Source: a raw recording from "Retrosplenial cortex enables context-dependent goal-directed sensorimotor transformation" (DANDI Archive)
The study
Thirsty head-fixed mice learn to lick for water within 1 s of a 3 ms deflection of one whisker, but only while one of two background noises plays; licking after a 10 ms tone is always rewarded. The authors ask how context changes the flow of cortical activity from sensation to movement.

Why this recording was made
It is one of many sessions, here a calcium-insensitive control (mouse PB192, female, P71). The marker is GFP (line inferred), so brightness changes reflect blood, movement or stray light, not calcium. One panel shows widefield dF/F of the left dorsal cortex through the cleared skull; single cells are not resolved. Anterior is right, lateral up, midline along the bottom; the top right corner is outside the brain. Grey runs from -1.9% (black) to +4.1% (white), relative to each pixel's 25th percentile in the clip. There are 200 frames over 0-29.85 s, each averaging 15 raw frames (0.15 s), lightly smoothed, with no haemodynamic, motion or bleaching correction. Brown noise plays (whisker rewarded). Events: whisker 2.9 s, first lick ~3.6 s; tone 16.8 s, lick ~17.3 s; whisker 24.5 s, lick ~25.0 s; all with water. Other movements are not listed.

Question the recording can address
Without a calcium signal, does brightness change around stimuli, licking or at other times, and if so where and when?

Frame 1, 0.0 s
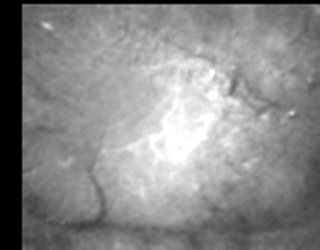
The dorsal cortex of an awake, thirsty mouse is seen through cleared skull, with GFP-filled tissue lying beneath and among pial arteries and veins. GFP does not report calcium, so spiking cannot brighten it directly. Haemoglobin, however, absorbs both the excitation light and GFP's emission. When active neurons, arousal or movement dilate arterioles, usually over about a second, more blood should dim the tissue; constriction or drainage should brighten it. The session therefore asks how much of a "cortical response" to whisker, tone or licking could arise without a calcium signal.

No listed stimulus has yet occurred, but the cortex is already far from uniform. A central territory, which by approximate atlas position spans limb and tongue-jaw sensorimotor cortex, is several percent above its own low reference, saturating in places, with bright branching lines that look like pial vessels. The likely reading is that this region holds relatively little blood now, perhaps with constricted arteries, after or before a fuller state. The draining vein and the midline, probably the sagittal sinus, stay darker, nearer their reference. Adjacent light and dark edges along the anterolateral vessels suggest slight brain displacement as well. What preceded this, perhaps unlisted movement or a slow vasomotor swing, cannot be told from one frame.

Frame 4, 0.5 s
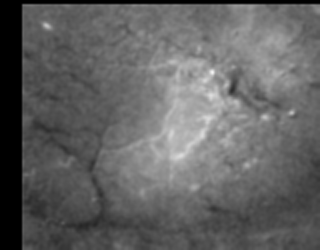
The cortex is probably taking up blood in its finest vessels: with no listed stimulus yet, GFP signal falls steadily over half a second across nearly the whole hemisphere. Tissue loses about 1% anteriorly and 1.4-1.9% in central and posterior cortex, as the saturated patch resolves into separate bright pial branches. More haemoglobin in capillaries and small vessels would absorb more excitation and emitted light.

The loss is diffuse, and no vessel stands out in it. The central branches keep their bright contrast, about 0.5% above the tissue beside them, so these pial arteries have not visibly dilated. The posterior draining vein is darker than its surroundings but falls no faster than they do. A change in illumination could therefore explain part of the loss, although its gradient, steepest over central and posterior cortex, favours a tissue cause. The still-bright branches fit the earlier low-blood reading of the centre. The trigger may be arousal or unlisted movement before the clip began. A spontaneous, calcium-free swing this large could distort a pre-stimulus baseline.

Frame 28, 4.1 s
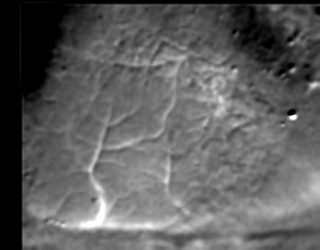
The mouse probably starts moving soon after the whisker stimulus and before its first detected lick, changing its venous blood and then shifting the brain. Before the stimulus the posterior draining vein, darkest between 0.8 and 1.2 s, loses most of its contrast by 1.7 s, and the cortex stays fairly steady until 2.9 s. By 3.2 s this vein and the midline channel it joins, probably the sagittal sinus, have brightened, and at 3.3 s, about 0.3 s ahead of the lick, their junction saturates; they stay bright through 4.1 s. A partly emptied vein absorbs less light. Locomotion has been reported to lower haemoglobin early in such draining veins, before cortical blood volume rises (PMC11931294); stray light or defocus would also brighten dark vessels most.

Paired light and dark edges come later, strong only by 4.1 s, so displacement does not start the venous change. The posterolateral cortex falls below scale behind an abrupt border at 3.5 s that then retreats, more like shadowing than vasodilation. Posterolateral tissue near barrel cortex dims only slightly and briefly at 3.3 s, too early and small to count as touch-evoked dilation. The central branches, bright until the first lick, lose that contrast by about 4.0 s.

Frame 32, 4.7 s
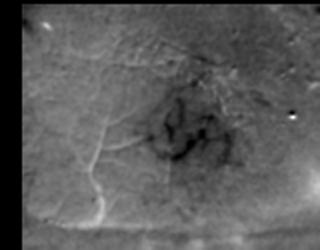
Arteries of the central sensorimotor cortex, around limb and tongue-jaw areas, are now most likely dilating. A crooked, branching network is faint at 4.2 s, clear by 4.5 s, and near the bottom of the scale in its main branches by 4.7 s, while the tissue around it dims by an estimated 1-2%. The branches lack paired bright edges and darken as displacement edges elsewhere weaken, so wider, blood-filled pial arteries explain them better than movement. Their bright contrast began to fall at about 3.7 s, close to the first lick and 0.5 s after the veins brightened, and reversed near 4.0 s. This fits neurovascular coupling to movement or arousal. The site points less clearly to barrel cortex, and the trigger remains a guess.

The posterior vein and midline sinus fade unevenly, dimming at 4.2 s and rebounding at 4.3 s, probably tracking repeated jaw or body movement. The posterolateral shadow is nearly gone by 4.2 s, too fast for vasomotion. Because the same branches started bright, they were probably narrower before, as the opening low-blood reading supposed.

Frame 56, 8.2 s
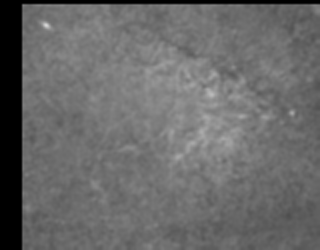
The central sensorimotor cortex, around limb and tongue-jaw areas, completes a full cycle of arterial filling and emptying. Arterial darkening peaks near 4.8 s, as the posterior vein and sinus surge to saturation once more and then fall by about half within 0.3 s. By 5.3 s, about 1.7 s after the first lick, dimming has spread from the arterial branches into the tissue between them, nearly a third of it below scale, as expected when blood from dilated arteries fills the finer vessels. Finer posteromedial branches join from about 5.0 s, and by 5.8 s the branches stand out again. Recovery starts anterolaterally, leaving a diffuse posteromedial remnant at 7.0 s that is gone by 7.7 s. By 8.2 s the main artery, black at 4.7 s, is slightly brighter than its surroundings. Its bright contrast is about 0.3%, less than the 0.4% before the whisker moved, so it has probably narrowed back toward its starting calibre, not past it.

This seconds-long course supports dilation over displacement, though the trigger, licking, movement or arousal, stays open. The posterior vein and sinus stay moderately bright until about 6.5 s, so their change is not just jerks of movement; a sustained shift in venous volume or oxygenation may contribute.

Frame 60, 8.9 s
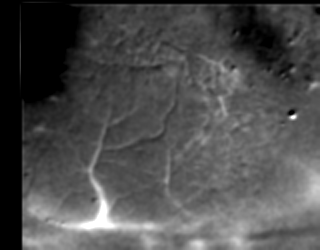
The mouse is probably making an unlisted movement, because the pattern seen around the first lick returns about 5 s later with no listed stimulus. The posterior vein and midline sinus, level with tissue at 8.4 s, brighten by 8.6 s and saturate at their junction by 8.7 s. The gain is greatest there and fades up the tributaries, and the main trunk lacks paired edges. A quick venous pressure change that partly empties the channels, as straining or body effort might cause, fits this better than sideways displacement. Defocus or stray light could still contribute.

Smaller branches and anterolateral spots do gain paired edges, so the brain also shifts. The posterolateral shadow falls abruptly only by 8.9 s, after the veins brighten, so it cannot be their initial cause. The sensorimotor arteries have not clearly darkened. This recurrence suggests that movement alone suffices, whether or not a whisker stimulus precedes it.

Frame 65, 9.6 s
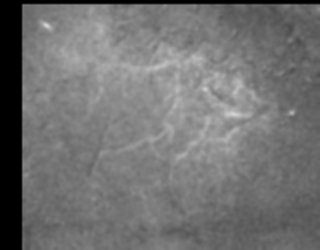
The mouse's brief movement has probably ended, and a slower, cortex-wide brightening follows. The posterolateral shadow shrinks to a corner by 9.0 s and is gone by 9.2 s. The posterior vein and midline sinus lose most of their brightness in the same 0.15 s, keeping only a faint remnant near their junction until about 9.3 s. Such rapid reversal fits mechanical displacement, stray light or venous pressure, not arteriolar relaxation. Unlike after the first lick, no prolonged venous change remains.

From 9.0 to 9.6 s the tissue gains roughly 1-1.5%, most clearly posterolaterally and centrally, while central and lateral pial branches brighten beyond it, the lateral one having been partly dark at 8.9 s. With weaker paired edges, falling blood volume, perhaps with vessel narrowing, is plausible; residual displacement or changing illumination could contribute. One second after movement onset, the central arteries show no darkening like that at 4.7 s, so movement does not reliably evoke dilation at this delay.

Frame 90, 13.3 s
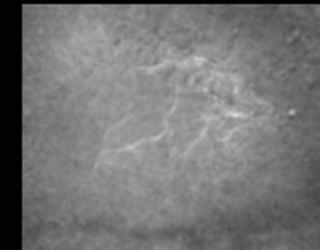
The cortex probably passes through a slow drift in blood volume, ended by a new unlisted movement; no stimulus is listed here. By 10.2 s the central artery's upstream stretch, bright at 9.6 s, is slightly darker than its surroundings, a weak hint of dilation about 1.6 s after the 8.6 s movement. That contrast is bright again by 11.0 s. The tissue keeps dimming, by 1.5% or more from its 9.8 s peak, to a low near 11.7-11.9 s, most clearly posteriorly. Because tissue darkens while the central arteries brighten, local arterial filling does not explain this low; blood volume from other sources, arousal or changing light may.

At 12.2-12.5 s the posterior vein and sinus darken and paired edges cross the vessels, so the brain shifts and the veins may briefly hold more blood. Within 0.3-0.5 s they reverse, bright by 12.8 s, with the dark corner now at the anterolateral edge of the brain rather than posterolateral. By 13.3 s venous brightness and dark corner have gone, yet tissue and arterial branches stay bright, much as at 9.6 s. This repeat links cortex-wide brightening to movement, perhaps through expelled blood or vessel narrowing, though altered illumination remains possible.

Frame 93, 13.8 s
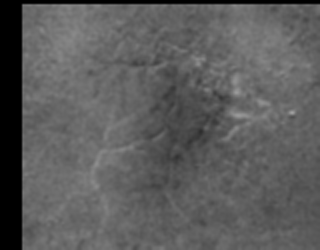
The central sensorimotor cortex, around limb and tongue-jaw areas, begins a brief, small wave of filling, about 1 s after the unlisted movement that brightened the veins from 12.6 s and well before the tone. By 13.5 s the main artery's lateral stretch and a neighbouring anterior branch lose much of their bright contrast. The tissue around them darkens by 13.7 s, and by 13.8 s several branches are darker still. The centre loses about 1.5%, two to three times the loss in far posterior cortex. Lateral and anterolateral cortex dim too, by nearly 1%, while only the corner at the brain's edge brightens, so a uniform change in illumination does not fit.

The main artery's posteromedial stretch and its finer continuation stay bright, as if dilation began in the lateral, probably upstream, branches and had not reached them. Paired edges on the lateral vessel suggest some displacement, but not the broad, growing central dimming. The branches darken along much the same paths as at 4.7 s, with about a quarter of that contrast. This supports movement or arousal as a sufficient trigger for a small dilation, without whisker stimulus or reward.

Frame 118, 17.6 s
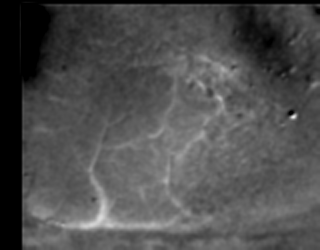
The mouse's tone-evoked movement probably brings back the venous pattern just before its first lick. At 17.0 s, 0.2 s after the tone, the posterior vein is still slightly dark; it and the sinus begin to brighten in the next 0.15 s, are clearly bright by about the first lick at 17.3 s, and by 17.6 s a more anterior tributary is bright too, while shadows cover both the posterolateral and anterolateral margins. The veins brighten smoothly without paired edges, so a pressure-driven loss of venous blood remains plausible, although stray light could contribute. The same signature has followed a whisker stimulus, a tone and no listed stimulus, so it tracks movement rather than touch or sound.

Before the tone, the central filling ended by 14.4 s without reaching the posteromedial branches. The tissue then brightened to a peak near 15.0 s and dimmed posteriorly, while the central arteries stayed bright, probably narrowed. At 16.7 s, just before the tone, displacement edges appear and the vein and sinus reach their darkest, so the mouse was probably already moving. A patch near barrel cortex is about 0.3% below nearby tissue from 15.8 s and dips slightly further at 17.3-17.6 s, with no touch given. Such drifts could masquerade as a tone response.

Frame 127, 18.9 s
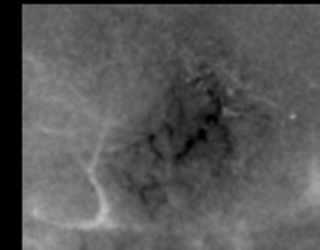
The arteries of the central sensorimotor cortex, around limb and tongue-jaw areas, dilate again, now after the tone. The main artery, bright at 17.6 s, loses that contrast by 18.0 s, is dark by 18.5 s and nears the bottom of the scale by 18.9 s with its branches, while nearby tissue dims by roughly 1%. Loss of contrast begins within a few tenths of a second of the first lick, much as in the whisker trial, so neurovascular coupling to licking, movement or arousal is more likely than a touch or sound response.

The movement component reverses faster: shadows, displacement edges and most venous brightness collapse between 18.3 and 18.5 s. The posterior vein then rebrightens modestly while the arteries darken, opposite changes that uniform illumination cannot explain; a slower venous volume or oxygenation change may contribute.

Strong arterial darkening has followed both rewarded lick bouts, whereas the shorter unlisted movements were followed by only a weak hint near 10.2 s and a small, brief dilation at 13.8 s. The response therefore looks graded, with longer movement, licking or reward perhaps adding to it.

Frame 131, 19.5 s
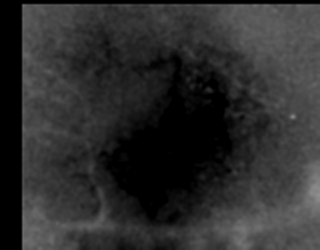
Blood probably now fills the finer vessels and tissue supplied by the dilated central arteries, across limb and tongue-jaw sensorimotor cortex. The arterial branches thicken and lengthen by 19.1 s. At 19.2 s lighter tissue islands still lie between them, but these dim by 19.4 s, and by 19.5 s almost the whole territory is below scale, hiding its true depth. The posteromedial border follows the outermost branches, as expected of a shared arterial supply. This artery-then-tissue order repeats the whisker trial at 4.7-5.3 s, again about 2 s after the first lick, supporting a vascular response to licking, movement or arousal.

A lateral branch darkens toward a diffuse posterolateral patch that probably includes whisker somatosensory cortex. No whisker deflection was delivered here, yet this area falls to about -1%, well below its minimum of about -0.4% after the first whisker deflection, so dimming there need not reflect the task's touch stimulus. The posterior vein dims with its surroundings, notably between 19.1 and 19.2 s, yet stays relatively bright. This broader loss may combine rising blood volume with movement or changing light.

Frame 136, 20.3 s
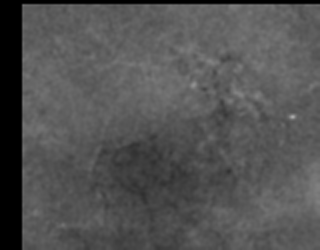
The dilated central arteries probably constrict again, and blood leaves the limb and tongue-jaw sensorimotor cortex. The main artery's lateral, probably upstream, stretch loses contrast first, by 19.6 s. By 19.8 s the tissue has risen back above the scale's floor, while anterior and posteromedial branches remain dark. These then fade, and by 20.3 s, 3 s after the first lick, only a diffuse posteromedial remnant is left, around limb and trunk cortex. The whisker trial showed a similar remnant at 7.0 s, so a shared vascular cycle following licking, movement or arousal gains support.

Posterior and lateral cortex also brighten, by roughly 1%, and the posterolateral patch is nearly gone by 19.8 s. The posterior vein loses its bright contrast mainly because the surrounding tissue catches up, consistent with blood draining toward it, though changing illumination could add to the widespread gain. Paired edges persist on anterolateral vessels, so slight displacement remains, but it cannot explain this ordered central recovery.

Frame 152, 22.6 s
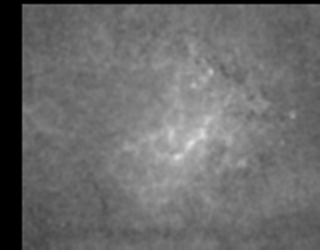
The central arteries, over limb and tongue-jaw sensorimotor cortex, probably narrow back to the calibre they had before the tone, leaving this territory with relatively little blood. The posteromedial remnant of the filled state is nearly gone by 20.7 s. Recovery is not smooth: much of the cortex then dims by roughly 0.5-1% to a low near 21.5 s, whether from blood volume or changing light. Even so, the main artery's contrast has turned bright and strengthens, with its branches, through 22.2 s; the surrounding tissue gains about 1-1.5%, mostly by 22.6 s. Artery before tissue mirrors the earlier filling in reverse, as expected if constriction upstream lets downstream vessels empty.

The branches end about 0.5% brighter than the tissue beside them, against 0.45-0.5% before the tone, so there is no clear overshoot. The posterior vein is level or slightly dark, and displacement edges weaken anterolaterally, so the movement signature is absent. The return, 4-5 s after first lick, is fuller than at 8.2 s, and spontaneous vasomotion could contribute. A stimulus arriving on such a moving baseline would be hard to read: mere arterial relaxation could resemble a negative response.

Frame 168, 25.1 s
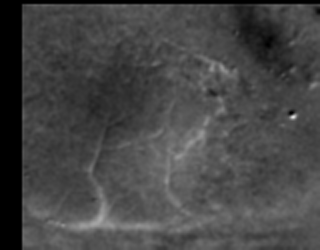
The mouse probably starts moving before this whisker stimulus. At 24.3 s, 0.2 s ahead of it, paired edges already mark anterolateral vessels and the tissue dims. The posterior vein and midline sinus are dark, as they were around 23.0 s before coming level with tissue at 23.4 s. More venous blood, from straining or breathing, or brain displacement could explain this. Through 24.6 s the vein shows paired edges; by 24.9 s, just before or at the first lick, vein, sinus and anterior tributary are smoothly bright, and by 25.1 s a dark corner marks the brain's anterolateral edge. The familiar movement signature is thus preceded by venous darkening, as it was before the tone.

A posterolateral patch, near whisker somatosensory cortex, is already faintly dark by 23.6 s, deepens from 24.3 to 24.6 s, and has begun to ease against its surroundings by 25.1 s. It begins well before the whisker moves and deepens within about 0.1 s afterwards, too early for touch-evoked dilation; movement, shadow or earlier vasomotion is likelier. The central arteries stay brighter than their surroundings, so dilation has not yet clearly begun, as expected this soon after licking starts.

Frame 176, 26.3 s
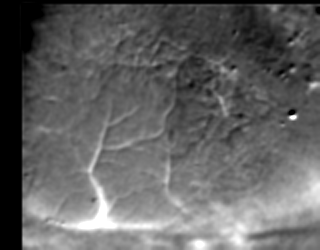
The mouse's licking and movement probably now drive both familiar components: a mechanical and venous one, and the start of arterial dilation. The posterior vein, its anterior tributary and the midline sinus keep brightening, saturating at their junction by 25.4 s and peaking near 25.8 s. The posterolateral shadow appears only at 25.2 s, after the veins, is large from 25.4 to 26.0 s and mostly retreats by 26.3 s while they stay bright, so shadowing cannot explain the venous change. Strong paired edges laterally show that the brain also moves.

The central main artery loses over half of its bright contrast by 25.5 s, about 0.5 s after first lick, and the rest by 26.0 s, somewhat later than in the earlier rewarded trials. By 26.3 s a central-to-lateral territory dims by roughly 0.5-1%, ending sharply along a bright vein; early filling is likely, though displacement roughens the pattern.

The posterolateral patch seen at 25.1 s brightens with its surroundings by 26.1 s, about 1.6 s after the whisker moved, when touch-evoked dilation should be visible. It gives no support to a separate barrel-cortex response, though shadow and movement could hide a small one.

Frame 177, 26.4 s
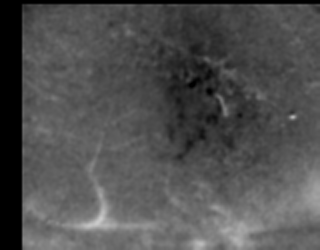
The mouse's brain probably settles back as a burst of movement eases, uncovering arterial filling already under way in the central, limb and tongue-jaw, sensorimotor cortex. Within 0.15 s the paired edges collapse, the posterolateral shadow vanishes, and the posterior vein, its tributaries and the midline sinus lose most of their brightness. That is too fast for vasomotion, and matches the abrupt reversals near 4.2 and 18.4 s. The vein and sinus remain moderately bright near their junction, so some venous change outlasts the jerk.

A central-to-lateral territory now stands out darker, by roughly 1%, with near-black spots and short crooked stretches lacking bright partners, probably dilated arterial branches. At 1.4 s after the first lick, this fits both earlier rewarded trials. The sudden contrast is likelier unmasking than 0.15 s of dilation, as surrounding tissue also dims slightly. The sharp border at 26.3 s has become diffuse, so it was largely displacement, not the edge of filling.

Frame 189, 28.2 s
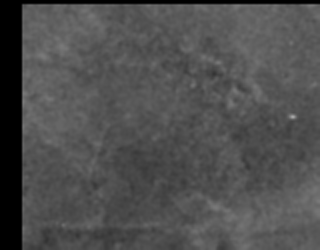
The central arteries, over limb and tongue-jaw sensorimotor cortex, probably finish dilating and then constrict, completing a third cycle after rewarded licking. Their branches stay dark, darkest near 26.7 s, while the posterior vein and midline sinus surge to saturation at 26.7 s and fall near tissue level by 27.0 s, so arterial filling and the movement-linked venous signal are separable. Displacement edges return briefly anteriorly with that surge, so the movement burst had not fully ended.

Arterial contrast fades laterally from 27.0 s, while fine posteromedial branches darken and then blur into diffuse dimming by 27.9 s, as expected if blood passes into finer downstream vessels. By 28.2 s, 3.2 s after the first lick, most has cleared, with timing and a posteromedial remnant like those at 7.0 and 20.3 s. The last brightening is fast and widespread, so changing light may contribute. Almost no tissue went below scale; the centre bottomed near -1.2%, against -1.9% at the scale's floor in the earlier two. This filling was probably weaker, perhaps reflecting different movement or starting vessel tone.

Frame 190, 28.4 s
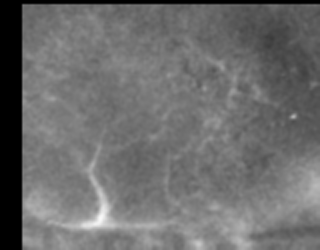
The mouse probably makes another movement, emptying or displacing the posterior vein and midline sinus once more. Within about 0.15 s, both go from near tissue level to more than 2% higher around their junction. The gain fades up the tributary without paired edges, and a thinner anterior tributary brightens too. Expelled venous blood fits this smooth gradient, though defocus or stray light could contribute. At 3.4 s after the first lick, with no new stimulus listed, continued licking or a body movement could be the cause.

Only the corner at the brain's anterolateral edge dims; anterolateral and anteromedial cortex both brighten, the latter more diffusely, with altered lighting or brain tilt possibly contributing. The posterolateral cortex has no shadow, so shadowing there is not needed for the venous signal.

The remaining tissue gains roughly 0.5-1%, too abruptly for arterial constriction alone. The fine central branches also turn bright, but their contrast against neighbouring tissue climbs at the steady pace it has kept since about 27.9 s, as continuing constriction would predict. A faint posteromedial dark remnant persists, consistent with slower blood drainage underneath.

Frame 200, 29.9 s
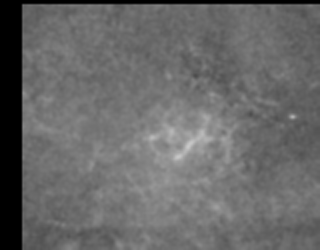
The central arteries, over limb and tongue-jaw sensorimotor cortex, probably constrict back to the calibre they had before this whisker trial, 4-5 s after the first lick. The main artery's bright contrast is visible by 28.7 s, dips slightly at 29.1 s, then strengthens to 29.9 s, when the tissue around it also brightens by roughly 0.5%. This artery-then-tissue order fits falling blood volume. The final contrast, about 0.5%, equals that just before the whisker moved, so the arteries show recovery, not over-constriction. The posteromedial dark remnant is level with its surroundings by about 29.4 s.

The posterior vein and midline sinus lose most of their brightness by 28.7 s, rebound weakly at 29.1-29.6 s, and nearly match tissue at the end, so the movement was brief. The arterial branches keep brightening after it ends, so their change is not part of the movement signature. A mottled lateral patch stays dark, perhaps residual filling or displacement.

Without a calcium signal, then, this cortex still shows fast movement-linked changes and slower arterial cycles after all three rewarded lick bouts, large enough to mimic or mask neural responses.

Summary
GFP cannot report spiking, so this cortex changes brightness mainly through haemoglobin absorption, brain movement and stray light. It opens with a very bright central territory (0.0 s), around limb and tongue-jaw sensorimotor cortex by approximate atlas position and probably low in blood. It then dims diffusely with most of the hemisphere within 0.5 s, its arteries unchanged.

Two components then recur. The fast one brightens the posterior vein and midline sinus, with marginal shadows and, usually later, displacement edges. It begins at or up to about 0.4 s before the first detected lick in all three bouts (3.2, 17.1 and 24.9 s), appears without listed stimuli at 8.6, 12.6-12.8 and 28.4 s, and can collapse within 0.15 s. Venous darkening and brain shift precede it at 12.3, 16.7 and 24.3 s, the last two just before a stimulus.

The slow one is probably arterial. Central branches start losing their bright contrast close to the first lick and are dark about 1-1.5 s later (4.7, 18.9 and 26.4 s); tissue follows, and a posteromedial remnant clears at about 3 s. The branches then turn bright again (8.2, 22.2 and 29.9 s), reaching about their pre-trial contrast at most. The third filling was weaker, and a small one followed an unlisted movement (13.8 s). Slow drifts between events shift the baseline.

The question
Yes: brightness changes by several percent without a calcium signal, around licking and at other times. The movie answers where and when clearly, but cause only partly. Veins, sinus and margins change with lick bouts and without listed stimuli (8.9 s); central cortex swings by 2.5-4% or more after rewarded bouts. No separate touch-evoked barrel-cortex response stands out: the posterolateral dimming at 25.1 s began before the whisker moved, and whisker cortex dimmed most after the tone (19.5 s). For comparison, in one GCaMP mouse (RD056) the same area brightened by about 1-2% within 0.3 s of whisker deflection; here it did not. Other controls repeat the pattern. A second session of this mouse shows the whole vein-then-artery sequence with no listed stimulus or reward, and mouse PB191 shows the venous change after a whisker deflection without a lick response. Movement or arousal therefore probably suffices. Stimulus, licking and reward still overlap in this clip, so a small sensory component cannot be excluded.

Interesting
1. The central arteries dilate most visibly, after whisker and tone trials alike. Limb somatosensory cortex also gains blood volume during locomotion in head-fixed mice (PMC8802326), and this territory includes tongue-jaw areas used in licking; it may also simply have the most visible arteries. I am fairly confident of dilation, less so of the trigger. Two-photon diameter measurements with paw, tongue and pupil video, including unrewarded licking, would test it.

2. The posterior vein and sinus brighten smoothly, often before the first lick and before the posterolateral shadow. Draining veins near the sinus are reported to lose haemoglobin at locomotion onset, ahead of the cortical rise, perhaps making space for it (PMC11931294). I have moderate confidence in partial emptying, because defocus or stray light could add to it. Green reflectance at an isosbestic wavelength, with abdominal muscle recordings and a light-shielded window, would separate these.

3. The arteries return to a bright, probably narrow state 4-5 s after rewarded bouts, incompletely after the first and to about the pre-trial level after the others. They do not clearly over-constrict, but each trial starts from wherever this recovery, spontaneous vasomotion and earlier movement have left them, which may help explain the weaker third response. I have moderate confidence in the pattern, less in its effect on response size. Averaging many trials by movement onset and starting arterial calibre would test it.

